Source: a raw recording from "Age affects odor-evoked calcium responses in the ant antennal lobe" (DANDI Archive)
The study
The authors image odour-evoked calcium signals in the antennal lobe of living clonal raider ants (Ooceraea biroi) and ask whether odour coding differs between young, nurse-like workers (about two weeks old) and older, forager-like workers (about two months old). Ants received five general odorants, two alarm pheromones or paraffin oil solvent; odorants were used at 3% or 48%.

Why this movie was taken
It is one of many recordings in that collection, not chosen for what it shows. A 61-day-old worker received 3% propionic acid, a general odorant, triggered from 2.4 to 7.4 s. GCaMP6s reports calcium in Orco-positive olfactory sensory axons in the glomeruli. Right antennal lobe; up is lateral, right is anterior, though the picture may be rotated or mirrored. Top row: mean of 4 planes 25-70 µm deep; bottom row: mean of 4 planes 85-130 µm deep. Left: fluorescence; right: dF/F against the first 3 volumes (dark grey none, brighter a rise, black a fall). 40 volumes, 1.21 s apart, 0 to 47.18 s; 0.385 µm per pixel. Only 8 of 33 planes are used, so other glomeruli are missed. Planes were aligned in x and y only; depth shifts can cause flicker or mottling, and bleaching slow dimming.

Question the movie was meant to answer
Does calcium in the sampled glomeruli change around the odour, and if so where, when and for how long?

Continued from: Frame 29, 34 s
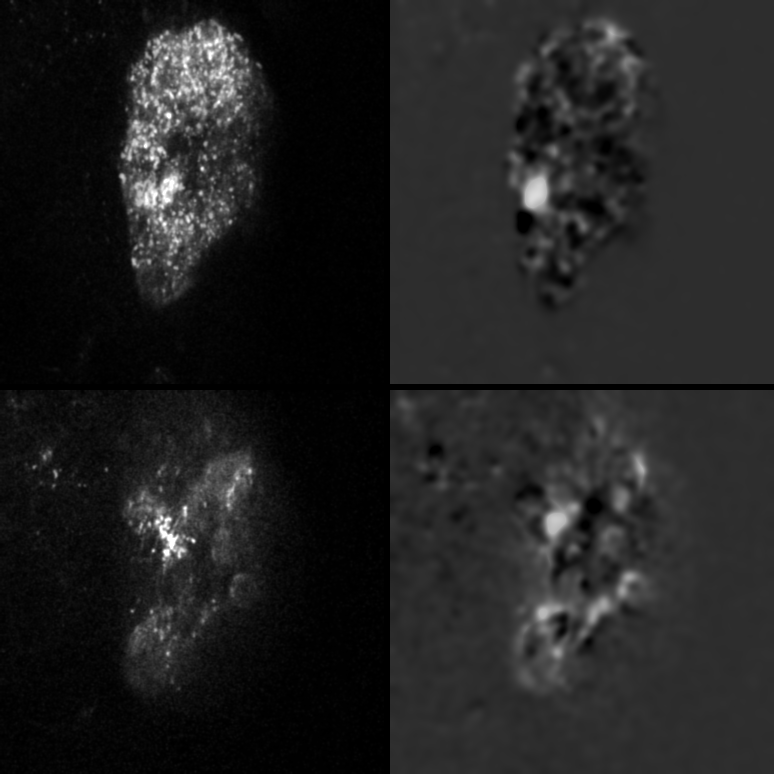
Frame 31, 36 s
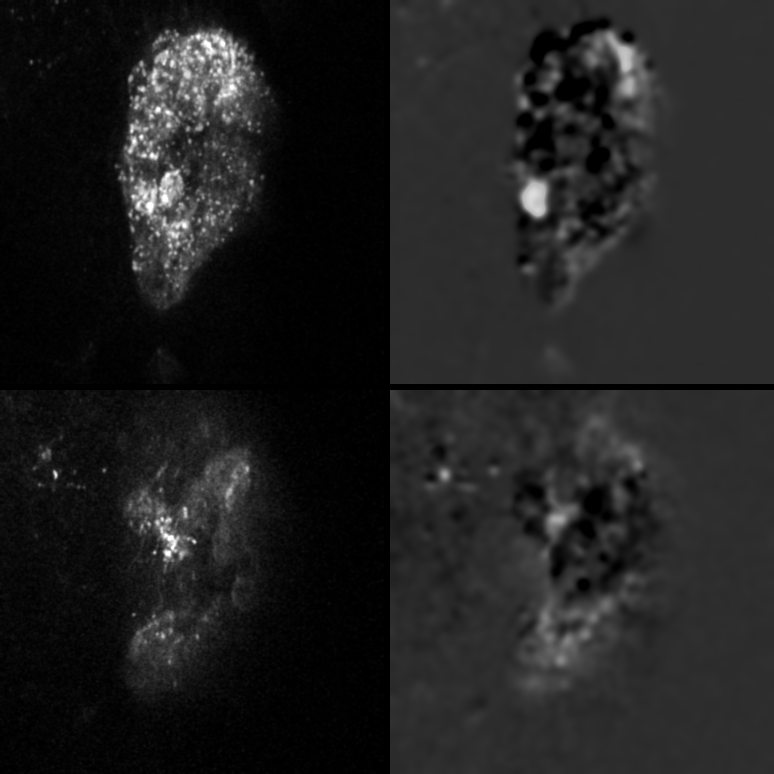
The antennal lobe undergoes one of its largest shifts so far, and the patch beside the deep axon junction weakens with it, from about twice its resting brightness to roughly 50% above rest. The patch shrinks at 35 s and dims further by 36 s. Calcium clearance could do this, but the timing points to motion, because the same patch dimmed during the large swing at 28 s and recovered one volume later. The dip alone cannot show whether the earlier brightness came from calcium or displacement. Part of the distant deep bright spot also turns to a small rise.

The superficial shift comes abruptly at 36 s. Deep falls cover the broad end while one flank rises, glomerular outlines sharpen, and a faint structure appears beyond the narrow end. The middle and the narrow end move about 0.4 to 0.5 µm apart along the lobe's length, so the tissue deforms as well as shifts. This mixture fits tilt, stretch or a depth change better than inhibition. Deeper, the ring-shaped glomerulus fades, the isolated lobe's rim gives way to a mottled rise, and falls spread through the larger lobe.

The superficial spot stays strong, even as the fall beside it largely disappears. Slow, late calcium there remains plausible, and no additional odour response is evident.

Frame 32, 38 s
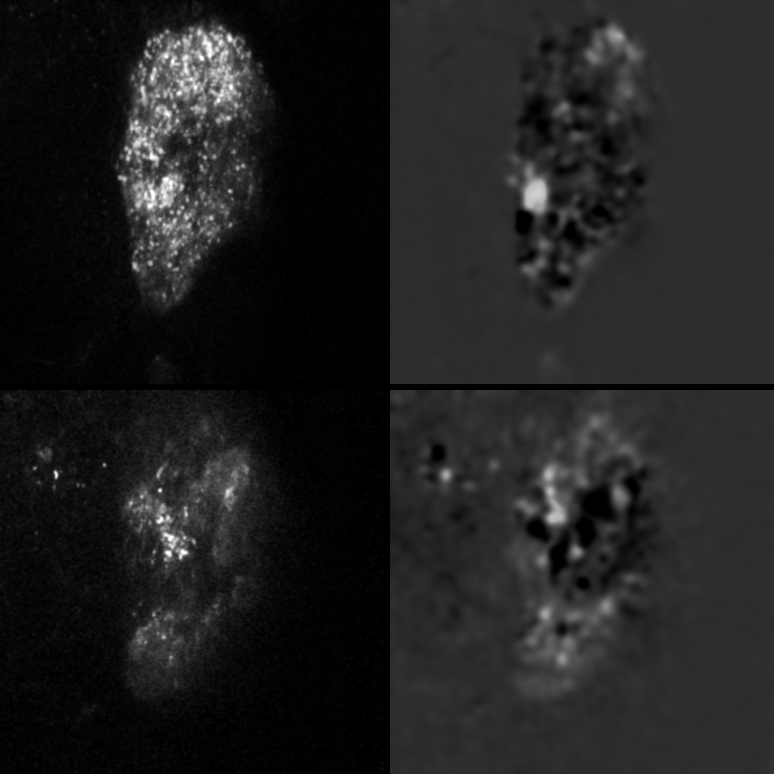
The antennal lobe partly reverses its 36 s shift within one volume, and the process above the deep axon junction returns and joins the weakened patch in a bright, continuous band, much as at 28 s. Fresh firing could brighten the process, but axons moving through the sampled depth explain its return better, because the larger lobe simultaneously breaks into sharp rises and falls. The patch itself stays near half its earlier rise. The distant deep bright spot keeps its small rise.

Superficially, the deep falls at the broad end become shallow mottling, the flank rise weakens and the faint structure beyond the narrow end fades. Recovery this quick again argues against bleaching.

The superficial spot stays strong but shrinks slightly, and a compact fall appears just toward the narrow end as the neighbouring bright pair loses its clear outlines. Motion therefore shapes the edges of this signal, although slow, late calcium remains plausible. No additional glomerulus responds.

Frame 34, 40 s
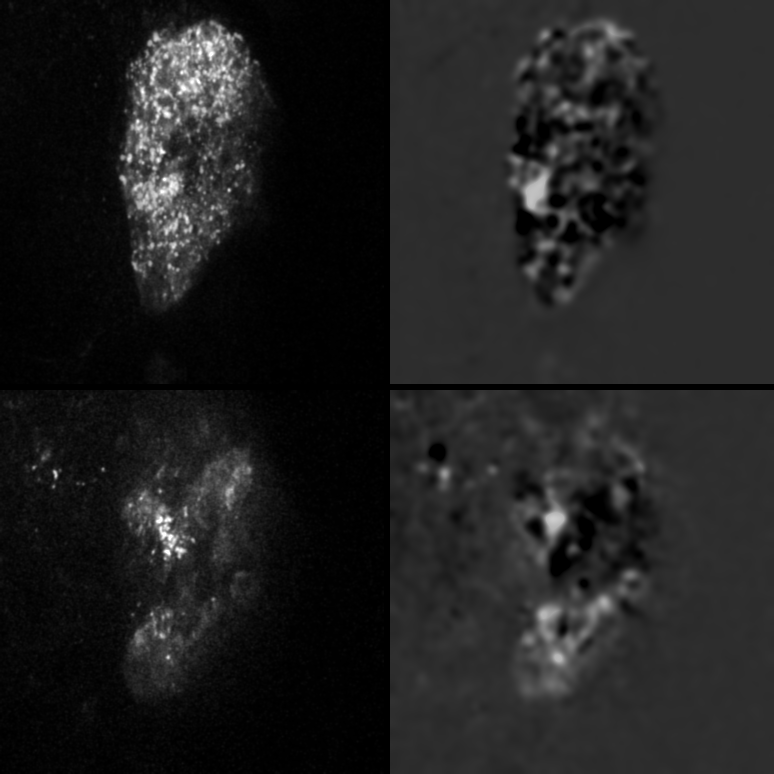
The antennal lobe returns toward its ring-exposing position, and the patch beside the deep axon junction recovers with it. By 39 s the process above the junction has largely gone and the patch is compact again; by 40 s it is larger and about as strong as before its 35 to 38 s dip. That dip was therefore tissue motion and not calcium clearance. What returns is a patch still twice as bright as before the odour, which fits a calcium signal that persisted while its axons were out of place. Meanwhile the strip and ring-shaped glomerulus strengthen over both volumes, as the isolated lobe's far end and several bright points rise.

The superficial neuropil barely changes until 40 s, when it breaks into coarser light and dark mottling. Deep and superficial tissue may move differently, or the movement may have begun partway through a volume, since planes are probably scanned in sequence.

The superficial spot remains bright but weakens to about 90% above rest and changes from an oval to a slanted wedge, with falls on both sides. Its bright neighbour loses its own pattern at the same time, so motion accounts for this distortion. Slow, late calcium remains plausible, and no additional glomerulus responds.

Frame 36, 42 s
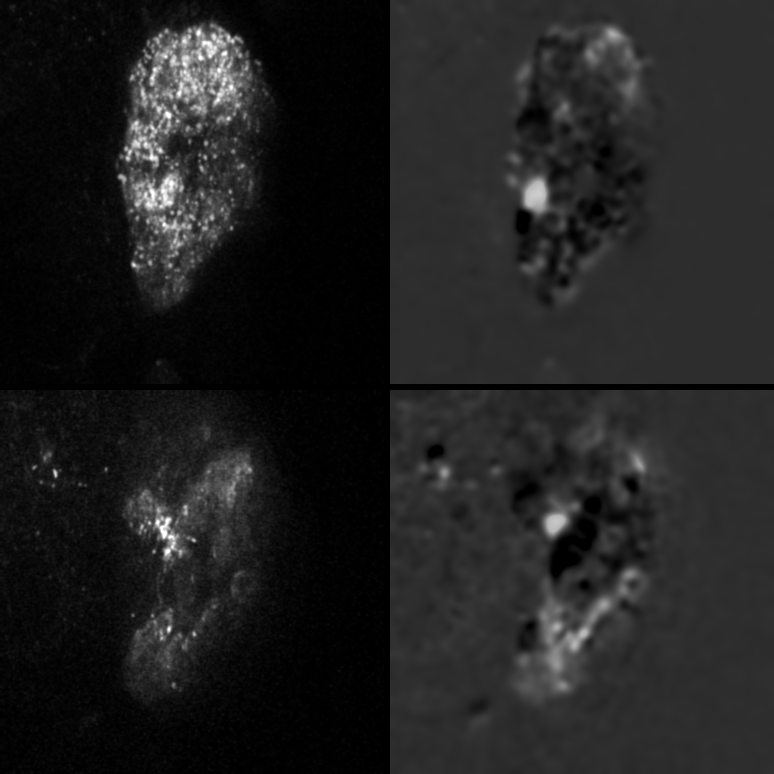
The antennal lobe holds its 40 s position for one more volume, then shifts by 42 s, and the superficial terminals change most. Their coarse mottling gives way to smoother, shallower signals, and the bright pair regains its outlines. A rounded area on the broad-end flank also rises, brightest along its edge. One glomerulus firing could look like this, but that flank also rose during the 36 s shift, so returning tissue position is likelier.

The superficial spot returns from a wedge to a compact oval and strengthens slightly, losing the fall on one side but keeping the one toward the narrow end. Its distorted shape was therefore temporary motion, while its persistence still fits slow calcium or drift.

Deeper, the ring-shaped glomerulus and its strip persist, and a thin process, probably an axon, becomes clearer between the axon junction and the isolated lobe as part of that lobe's margin falls. The junction patch loses about a third of its rise at 41 s and regains it at 42 s, again without lasting decay. The junction axons beside it are now about a quarter dimmer than at rest. They kept nearly their full brightness when the patch first rose, so this later loss cannot account for the patch's onset. No additional odour response appears.

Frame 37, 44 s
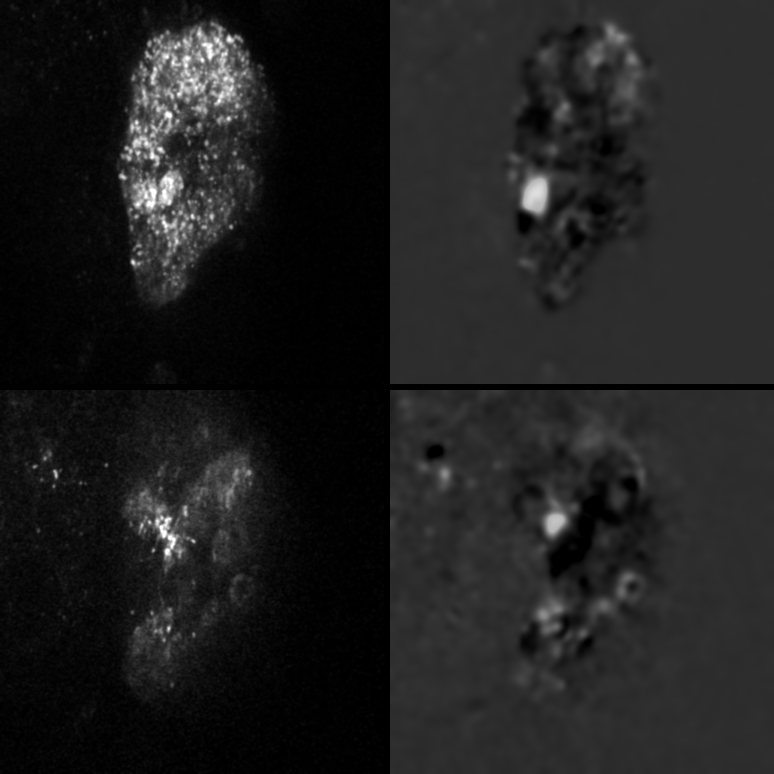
The antennal lobe shifts again within one volume, and its deep parts do not move as a unit. The strip leading to the ring-shaped glomerulus shrinks to a remnant and the isolated lobe's broad rise breaks into light and dark patches, yet the ring stays sharp. At the larger lobe's far end, falls join around a rounded interior as the bright edge thins to an arc. A dark band also runs along the junction beside the patch. Tilt or local deformation explains these mixed changes better than simultaneous firing and inhibition, because the structures exchange so quickly.

Superficially, the narrow-end falls ease and the bright pair separates into two clear bodies. The persistent spot overlies only one and strengthens as the outlines sharpen, while the other keeps nearly its original brightness and pattern. That fits slow calcium in one glomerulus better than displacement of both.

The junction patch is essentially unchanged, still about twice its resting brightness some 36 s after odour offset, and no additional odour response appears.

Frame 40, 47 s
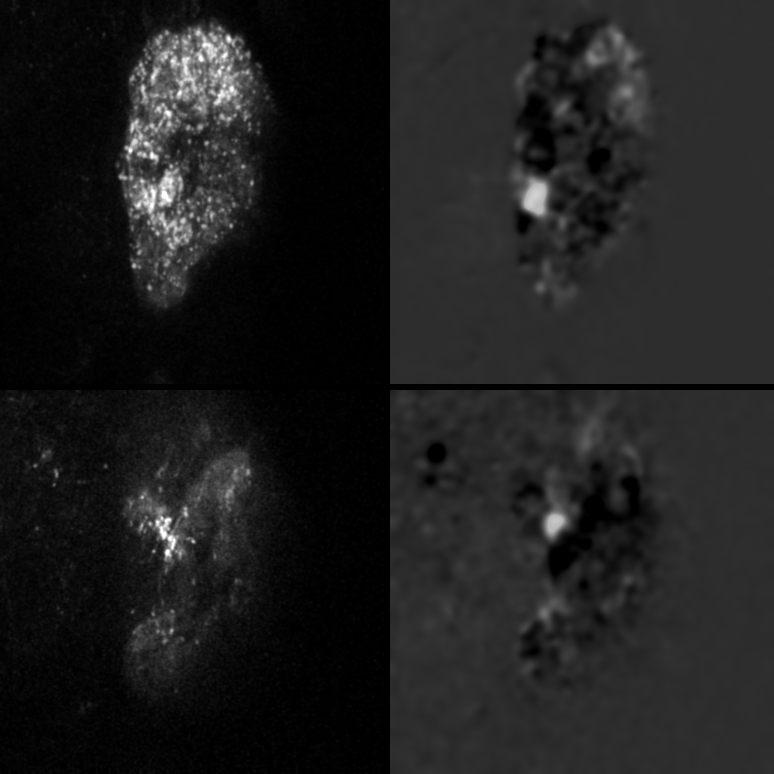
The antennal lobe keeps shifting to the end of the recording, while the Orco-positive patch beside the deep axon junction stays bright. The ring-shaped glomerulus vanishes at 45 s, returns weakly at 46 s and fades again by 47 s. The isolated lobe loses its rises, regains some beside a deep fall, then settles into mottled falls. Superficially, sharp falls appear near the persistent spot and mid-neuropil while the narrow end rises slightly. Tilt or depth change explains this mixture better than firing and inhibition.

The junction patch remains compact and about twice its resting brightness almost 40 s after odour offset. By now the ring and isolated lobe are again near their resting levels, so a general return of tissue position does not bring the patch down. Its onset during the pulse, its in-place brightening and its independence from the surrounding swings favour a lasting calcium response, although nearly 40 s without decay is unusual and a local depth change cannot be fully excluded. The superficial spot also persists and is probably slow calcium, or possibly drift, too late to be a typical odour response.

This trial therefore shows one probable calcium response to 3% propionic acid, confined to a small axon cluster or glomerulus. Motion could hide weaker ones, and unsampled glomeruli or Orco-independent neurons could also detect the acid.

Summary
In the antennal lobe, olfactory sensory axons deliver odour information to glomeruli, where they contact projection neurons and local interneurons. GCaMP6s here reports calcium only in Orco-positive sensory axons. At rest these axons filled a punctate superficial neuropil and, deeper, separate lobes around a bright junction.

About 3.6 s after the trigger (6 to 7 s), a small patch of axons or terminals beside that junction roughly doubled in brightness and stayed near that level to 47 s. Faint points already present brightened in place, while the surrounding deep tissue still matched its pre-odour appearance at 6 s. The patch dimmed at 28, 35 to 38 and 41 s and recovered each time. The two largest dips came with marked shifts of the tissue, so motion rather than calcium clearance explains them best.

A superficial spot emerged by 15 s, had more than doubled by 23 s, peaked near 30 s and persisted. A ring-shaped glomerulus, its strip and the isolated deep lobe changed within single volumes, with an especially large shift at 36 s. The living tissue was most likely moving in depth, tilting and deforming. Superficial falls deepened by 15 s and partly recovered, which bleaching alone cannot explain.

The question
Yes, probably, in one sampled place. Calcium appears to rise in a small axon cluster or glomerulus beside the deep junction: absent at 5 s, about 60% above rest at 6 s, about 90% at 7 s, and still about twice the resting level at 15, 31 and 47 s. Another ant of the same age given the same odour shows a similar patch beside bright deep axons, with the same onset and persistence. In flies, some Orco-positive axons also respond beyond odour offset (PMC5960692), though 40 s without decay is unusual. The evidence is not conclusive: no solvent control was examined, a third ant showed no such patch, and a second propionic acid trial in this ant showed no clear rise at the matching place, although large tissue movements and a different depth make that trial hard to compare. No other sampled glomerulus shows an odour-timed response. The superficial spot is too late for a typical one. Motion could hide weak responses, and unsampled glomeruli and Orco-independent neurons remain untested.

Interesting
1. The junction patch begins during the odour yet outlasts it by almost 40 s. Lingering acid, continued firing or slow calcium removal could sustain it, and a local depth change remains a weaker alternative. Confidence in an odour-triggered calcium response is moderate. Repeated odour and solvent trials with three-dimensional motion correction and a calcium-insensitive co-label would test this.

2. A superficial compartment fills in beside an initially bright one and stays bright (31 and 47 s), while that neighbour keeps its pattern through most of the recording. In this ant's second propionic acid trial the matching place rises more weakly, peaking near 29 s, but not in its ethanol trial. It could be late odour-linked or spontaneous calcium in one glomerulus, or drift. Confidence in calcium is moderate and in an odour link low. Longer recordings with no-odour trials would separate these.

3. Deep and superficial tissue change at different times, and parts of the lobe move in different directions (36, 40 and 44 s). Gut or muscle activity might deform the brain locally. I am fairly confident of motion and local deformation, but not of the source, because planes are probably scanned in sequence. Faster structural imaging with simultaneous video of mouthparts, antennae and abdomen would test this.

